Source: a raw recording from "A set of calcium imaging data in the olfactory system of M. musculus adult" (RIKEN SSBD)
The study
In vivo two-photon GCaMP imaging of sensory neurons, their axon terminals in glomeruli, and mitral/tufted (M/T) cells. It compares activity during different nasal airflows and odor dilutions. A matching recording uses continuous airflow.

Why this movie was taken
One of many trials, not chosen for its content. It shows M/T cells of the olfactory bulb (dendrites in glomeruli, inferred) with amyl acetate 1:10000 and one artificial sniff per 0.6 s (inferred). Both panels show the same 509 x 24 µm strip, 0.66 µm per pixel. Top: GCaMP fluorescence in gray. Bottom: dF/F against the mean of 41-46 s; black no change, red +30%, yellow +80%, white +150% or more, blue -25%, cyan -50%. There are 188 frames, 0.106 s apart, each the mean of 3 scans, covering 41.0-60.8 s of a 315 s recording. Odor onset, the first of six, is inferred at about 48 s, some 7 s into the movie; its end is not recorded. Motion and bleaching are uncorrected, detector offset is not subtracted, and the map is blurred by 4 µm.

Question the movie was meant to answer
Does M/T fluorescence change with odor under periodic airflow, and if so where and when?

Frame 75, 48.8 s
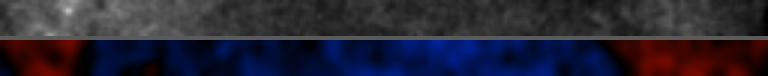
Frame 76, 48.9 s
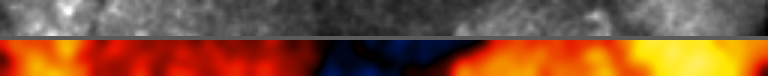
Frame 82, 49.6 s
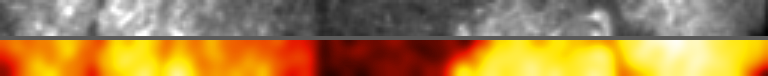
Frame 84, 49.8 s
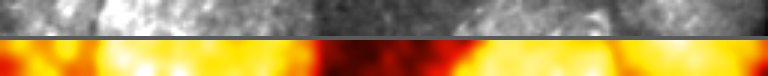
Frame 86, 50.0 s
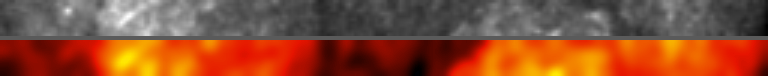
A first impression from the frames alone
Two odor peaks 0.5-0.6 s apart that may not depend on the air pulses. Seen here: two large GCaMP cycles (about 49.1-49.2 and 49.6-49.8 s) with a raised trough between. One volley per artificial sniff explains this simply. My notes also record two peaks about 0.55 s apart under continuous airflow, where the 0.6 s air rhythm is missing. Inference: the spacing could come from the bulb circuit (burst, feedback inhibition, rebound), from the animal's own breathing, or from a pulsed odor delivery shared by both trials. If it is circuit-generated, the periodic sniff may only be capturing an intrinsic odor-evoked rhythm near 1.8 Hz.

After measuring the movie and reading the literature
Two odor peaks remain without sniff pulses
When a mouse was given a brief smell, cells in its smell centre lit up twice about 0.6 seconds apart with pulsed air and, in at least two of four responding areas, also with steady air through the nose, but a smell that was itself delivered in pulses would look the same, so this does not show that the brain makes the rhythm.

What decides the cause cannot be tested here: there is no odor-concentration trace, no second sniff period, no breathing record, no sensory-terminal movie, and only one odor presentation per condition. What follows separates what is seen from what is inferred.

Seen. Mitral and tufted cells receive smell signals in glomeruli of the olfactory bulb. With air pulsed through the nose about every 0.6 s, the first odor presentation evoked two large calcium peaks in 4 of 4 responding regions, 0.53-0.60 s apart, with dips of 49-62 percentage points. This covers nearly the whole strip, including the far end; the non-responding control is the stretch between about 325 and 430 px. Before the odor most of the strip already oscillates at 1.67 Hz, so one volley per sniff is the plain explanation.

In the one matching recording with continuous airflow, same field, that rhythm is at least fivefold weaker in four regions and no longer stands out. Yet 3 of 4 responding regions show two peaks 0.55-0.61 s apart. The region around the bright spot does not pass, and a second region drops out when noise is doubled (p=0.065), so the firm count is 2 of 4. Motion, clipping, repeated frames, common gain and three-scan averaging do not produce it; simulated pairs are recovered within about 0.015 s. In this trial, then, two peaks did not need a strong air rhythm at the glomeruli.

Inferred. That does not make the rhythm intrinsic. The steady-air spacing is indistinguishable from the spacing under a known 0.6 s drive, the second peak is nearly as large as the first, and waveforms match the periodic ones after a delay of 0.14-0.18 s. I infer that the odor itself was pulsed by the same timed equipment (about 55%), a possibility the record raises. Burst, inhibition and rebound (15%), onset plus offset transients (12%), breathing (9%) and sensory adaptation (5%) remain. Against my reading: troughs are shallower under steady air, one region lacks the second peak, one exceeds its ringing limit, and a firing order shared by all regions is not secure. A common circuit clock would also give shared spacing.

The nearest paper I opened shows M/T cells following 2 Hz odor pulses at roughly constant airflow (PMC9145232). What is left as new is only a double peak under nominally steady flow with an unknown odor schedule. The likely source, Iwata et al. 2017, was not openly available; the file name suggests that these trials underlie its Figures 7 and S7.

Two concentration peaks under continuous flow would end the question; one flat odor step would make the double peak notable.

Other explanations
1. Onset burst, feedback inhibition and rebound within the bulb, about 15%. For: two peaks without a clear air rhythm, shallower troughs. Against: a match to 0.6 s would be coincidence; no consistent ringing. Not excluded.
2. Odor onset plus offset (flow or concentration transient at valve closing) with a pulse of about 0.6 s, about 12%. For: exactly two peaks. Against: fluorescence stays raised between them and the second is as large as the first. Not excluded.
3. The animal's own breathing or central respiratory drive, about 9%. Against: in B-E no pre-odor spectral peak near 1.7 Hz and no clear motion line; region A has only a weak 1.84 Hz peak, 1.8%. No breathing record.
4. Adaptation or oscillation in sensory neurons, about 5%. No terminal movie; the search gave no match.
5. Residual periodic airflow or a mislabelled condition, about 2%: the 0.6 s rhythm is at least fivefold weaker in C, B, D and E.
6. Motion, saturation, repeated frames, common gain, frame averaging or noise, below 2%: checks.

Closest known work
Nearest: PMC9145232 (passages read): mouse M/T cells couple to 2 Hz and 20 Hz odor pulses at roughly constant airflow. Same: M/T activity follows the odor's own time structure. Differs: electrophysiology, freely breathing animals, known pulses. Left as new: only a double calcium peak under nominally steady flow whose odor schedule is unknown.
PMC6597857 (passages read): artificial inhalation with GCaMP in M/T cells; inhalation-linked transients, with multiphasic excitation rare or absent in sensory neurons. Same: preparation type and per-inhalation responses; leaves room for a circuit source. Differs: no steady-flow condition in the passages read.
PMC8059884 (passages read): inhalation-linked glutamate signals onto M/T cells. Differs: glutamate imaging; no steady-flow double peak in the passages read.
PMC7378796 (passages read): respiration-locked OSN and M/T calcium in mice, cites Iwata 2017. Differs: respiration is the driver.
PMC13330860 (passages read): a sniff elicits and aligns theta oscillations in the human bulb without rapid sniffing. Similar in idea to the intrinsic rhythm; differs in species, signal and method.
PMC12506969 (passages read): airflow discrimination; secondary account of Iwata 2017.
PMC3027679 (passages read): simulated nasal flow in rats; no constant-flow double peak in the passages read.

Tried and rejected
Noise: rejected in 4 of 4 regions (periodic) and 3 of 4 (continuous) with single-hump nulls; with doubled noise continuous B drops out (p=0.065), leaving 2 of 4. Motion, saturation, repeated frames: rejected. Common gain: rejected by subtracting C. Frame averaging: each frame is the mean of 3 scans, 0.106 s, and the map is blurred by 4 um; simulation shows a spacing bias of at most about 0.015 s and no made-up peaks are expected from averaging. A fixed E, D, B order at every stage, in my first draft: narrowed, since only E before D holds firmly in the continuous trial. A 0.6 s air rhythm under continuous flow: not found as a peak, although the same measure finds it clearly in the periodic clip. Ringing: within baseline in A, D and E; B exceeds its limit (5.8 against 4.3) but also has isolated rises near 42.7, 46.95 and 52.4 s, the last inside the test window. Periodic E has a shoulder near 50.2 s, possibly a third sniff with residual odor; not relied on.

